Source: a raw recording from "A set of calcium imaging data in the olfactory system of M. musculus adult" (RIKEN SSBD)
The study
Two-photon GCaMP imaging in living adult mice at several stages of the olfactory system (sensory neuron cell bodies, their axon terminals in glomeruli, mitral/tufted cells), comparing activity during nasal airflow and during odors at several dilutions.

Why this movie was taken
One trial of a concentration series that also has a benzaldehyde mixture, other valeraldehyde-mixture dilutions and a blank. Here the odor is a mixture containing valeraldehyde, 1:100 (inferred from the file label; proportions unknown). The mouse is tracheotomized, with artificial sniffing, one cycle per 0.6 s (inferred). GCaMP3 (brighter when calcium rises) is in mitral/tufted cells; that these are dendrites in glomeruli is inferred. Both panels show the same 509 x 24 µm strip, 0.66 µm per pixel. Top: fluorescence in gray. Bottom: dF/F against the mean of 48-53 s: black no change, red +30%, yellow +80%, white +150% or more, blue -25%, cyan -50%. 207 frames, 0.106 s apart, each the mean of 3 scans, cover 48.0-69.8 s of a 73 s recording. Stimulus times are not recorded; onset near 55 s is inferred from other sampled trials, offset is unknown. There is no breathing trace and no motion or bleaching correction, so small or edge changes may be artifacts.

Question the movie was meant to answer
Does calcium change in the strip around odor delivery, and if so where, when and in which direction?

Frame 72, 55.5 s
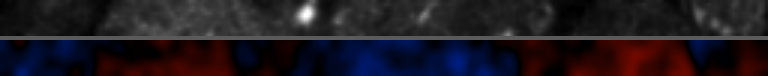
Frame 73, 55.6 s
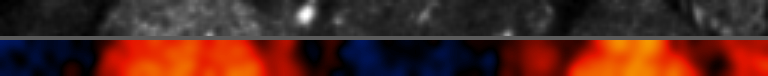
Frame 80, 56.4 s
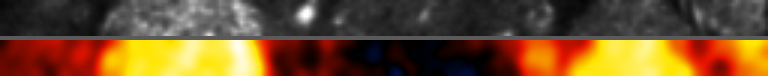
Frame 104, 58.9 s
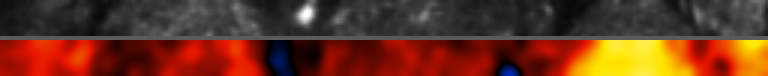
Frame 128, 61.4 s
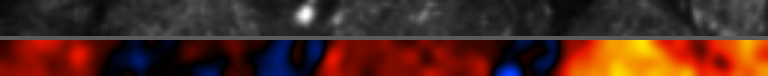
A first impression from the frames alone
One glomerulus ends its own response while the odor probably continues, and does so sooner at stronger odor. Frames: the large glomerulus reaches about 100-140% by 56.4-56.7 s, falls to about 10-30% by 58.9 s and to baseline near 61 s, while the dim glomerulus stays near 60-100% and the central and outer tufts gain drive. So neither a loss of odor nor bleaching explains the fall. Sibling trials (from the notes): half-decay is near 58.2 s at 1:100 and 1:300 but 59.3 s at 1:900, and at 59 s about 20, 33 and 62% remain. Knowledge: glutamate input to other glomeruli can adapt or facilitate (PMC8059884). Inference: concentration-dependent truncation, by receptor adaptation, sensory-neuron depolarization block, presynaptic GABA-B/D2 inhibition or periglomerular inhibition, would make response duration carry concentration in a direction opposite to simple gain.

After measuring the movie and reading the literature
Strong odor response fades before the odor ends
In single trials from one mouse, one glomerulus (an input unit of the smell system) lost most or all of its response to stronger odor seconds before its neighbors switched off, kept more of it when the odor was weaker, and in the three valeraldehyde-mixture trials became active again afterward.

What cannot be tested comes first. There is one mouse and one trial per dose, trial order may follow dilution, the odor was not measured, and sensory axons were not imaged. The cause is therefore inference.

What is seen: in 4 of 4 odor trials one large glomerulus lost response during the odor, nearly completely in three and partly at valeraldehyde mixture 1:900. At 1:100 it peaks at 105% at 56.5 s, halves by 58.2 s and is at baseline by 61 s, while the triangular glomerulus on the right still stands at 78%. Regions active late switch off or dip together near 61.5-62.3 s, in the blank as well, so the fall comes seconds earlier.

Does stronger odor end it sooner? The fraction of peak left about 3.5 s after the rise is 0.14, 0.24 and 0.56 at 1:100, 1:300 and 1:900, and the order holds in 22 of 22 tiles of the glomerulus and in absolute brightness. Against it, half-decay is 2.33, 2.43 and 4.02 s, so the two stronger doses are not separated; fitted time constants are not ordered; and the blank, not silent, also falls by about half.

A second event was not in the reader's note. In 3 of 3 valeraldehyde trials the glomerulus becomes active again, half-recovered at 62.7 s for 1:900, 63.0 s for 1:300 and 64.3 s for 1:100. The triangular glomerulus meanwhile is graded by dose, suggesting residual odor. Recovery size does not follow an inverse rule: 50, 64 and 20%. Benzaldehyde 1:100 and the blank show no such recovery.

Could processing make this? Three-scan averaging (0.106 s) is too short to create seconds-long falls. The color scale barely clips, normalization does not set the order, and drift is under 2 µm and unrelated to recovery. The excerpt ends at 69.8 s, so the return to baseline is unseen, and the 24 µm strip hides other glomeruli.

I favor loss of sensory drive (about 55%). At 1:100 the ramping neighbors switch off about 2 s before recovery is half complete, which disfavors fast lateral inhibition; local or presynaptic inhibition remains open. Sniff modulation is abolished only with benzaldehyde; at 1:100 it is near its pre-odor level.

The main effect is known. PMC8059884, opened, reports dose-dependent adaptation of glutamate input in 189 glomerulus-odor pairs, with weaker ones ramping up. Lecoq 2009 could not be opened. What is left as new is dose-ordered recovery timing in three single trials. The record mentions neither effect.

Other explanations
1. Lateral inhibition from other glomeruli, about 15%. For: the far-left and central regions rise as the large one falls at 1:100. Against: at 1:100 they are half-off at 62.07 s but recovery is half complete at 64.3 s; at 1:300 the central region is silent (0.01) yet the fall is nearly as deep, though the far-left is still at 0.17 and glomeruli outside the 24 µm strip are unseen.

2. Intraglomerular or presynaptic (GABA-B/D2) inhibition, about 15%. Local and graded; it would have to outlast the output by seconds. Not testable here.

3. Trial order or trial-to-trial variation producing the dose order, about 10%. Files run 13 = Bz 1:100, 19 = Val 1:300, 20 = Val 1:900; main's number was not given. Ordinary habituation predicts shorter later responses, the opposite, but dose and order are confounded.

4. Mitral/tufted block or indicator saturation, about 5%. Against: the peak is as high at 1:900, where decay is slowest.

5. Motion, bleaching, normalization or a shortened pulse as the main cause: not supported by neighbors, recovery, drift and absolute change. The odor time course itself was not measured.

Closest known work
Nearest, PMC8059884 (opened). Same: at higher dose, glutamate input to mitral/tufted tufts changes from persistent sniff-linked transients to strong adaptation; across 189 glomerulus-odor pairs in 4 mice, adaptation is greater at 10x than 3x; sniff coherence falls with dose; in awake mice strongly responsive glomeruli adapt more while weakly responsive ones ramp up. Differs: glutamate, not calcium, in the dose series. Left as new: only the later recovery whose timing follows dose, which I did not find in the passages read.

Lecoq 2009, PMC6666444 (tried, not available): title 'Peripheral adaptation codes for high odor concentration in glomeruli'; known to me only by title and citations, and could contain the recovery.

PMC8369031 (opened): review; sensory-neuron firing becomes more transient at high dose, axon calcium usually does not, Lecoq being the exception.

PMC11908152 (opened): non-monotonic dose responses in mitral/tufted glomeruli, said not to be rapid adaptation.

PMC13066794 (opened): mitral/tufted OFF responses anticorrelated with ON, fixed concentrations, dose dependence stated as untested. Here the same glomerulus is on, off, then on.

PMC8474650 (opened): adaptation across repeated presentations. PMC4672005 (opened): later sniffs resemble lower dose in spikes. PMC5890244 (opened): sister cells, first sniff only.

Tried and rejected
Clipping, repeated frames and drift as cause. Baseline normalization as cause: absolute change gives the same order. A bright sub-region as cause: 22 of 22 tiles agree. Half-decay as a dose measure: fails between 1:100 and 1:300. Exponential fits: time constants 2.41, 2.16, 3.15 s, not ordered by dose. 'Sniff modulation is lost at 1:100': rejected, it is at about its pre-odor level. 'Recovery is inversely ordered by dose': kept for time only, rejected for size. 'Exactly one glomerulus': rejected, the ring-like region shares the time course. The blank as a silent control: rejected, it has a 0.46 peak.

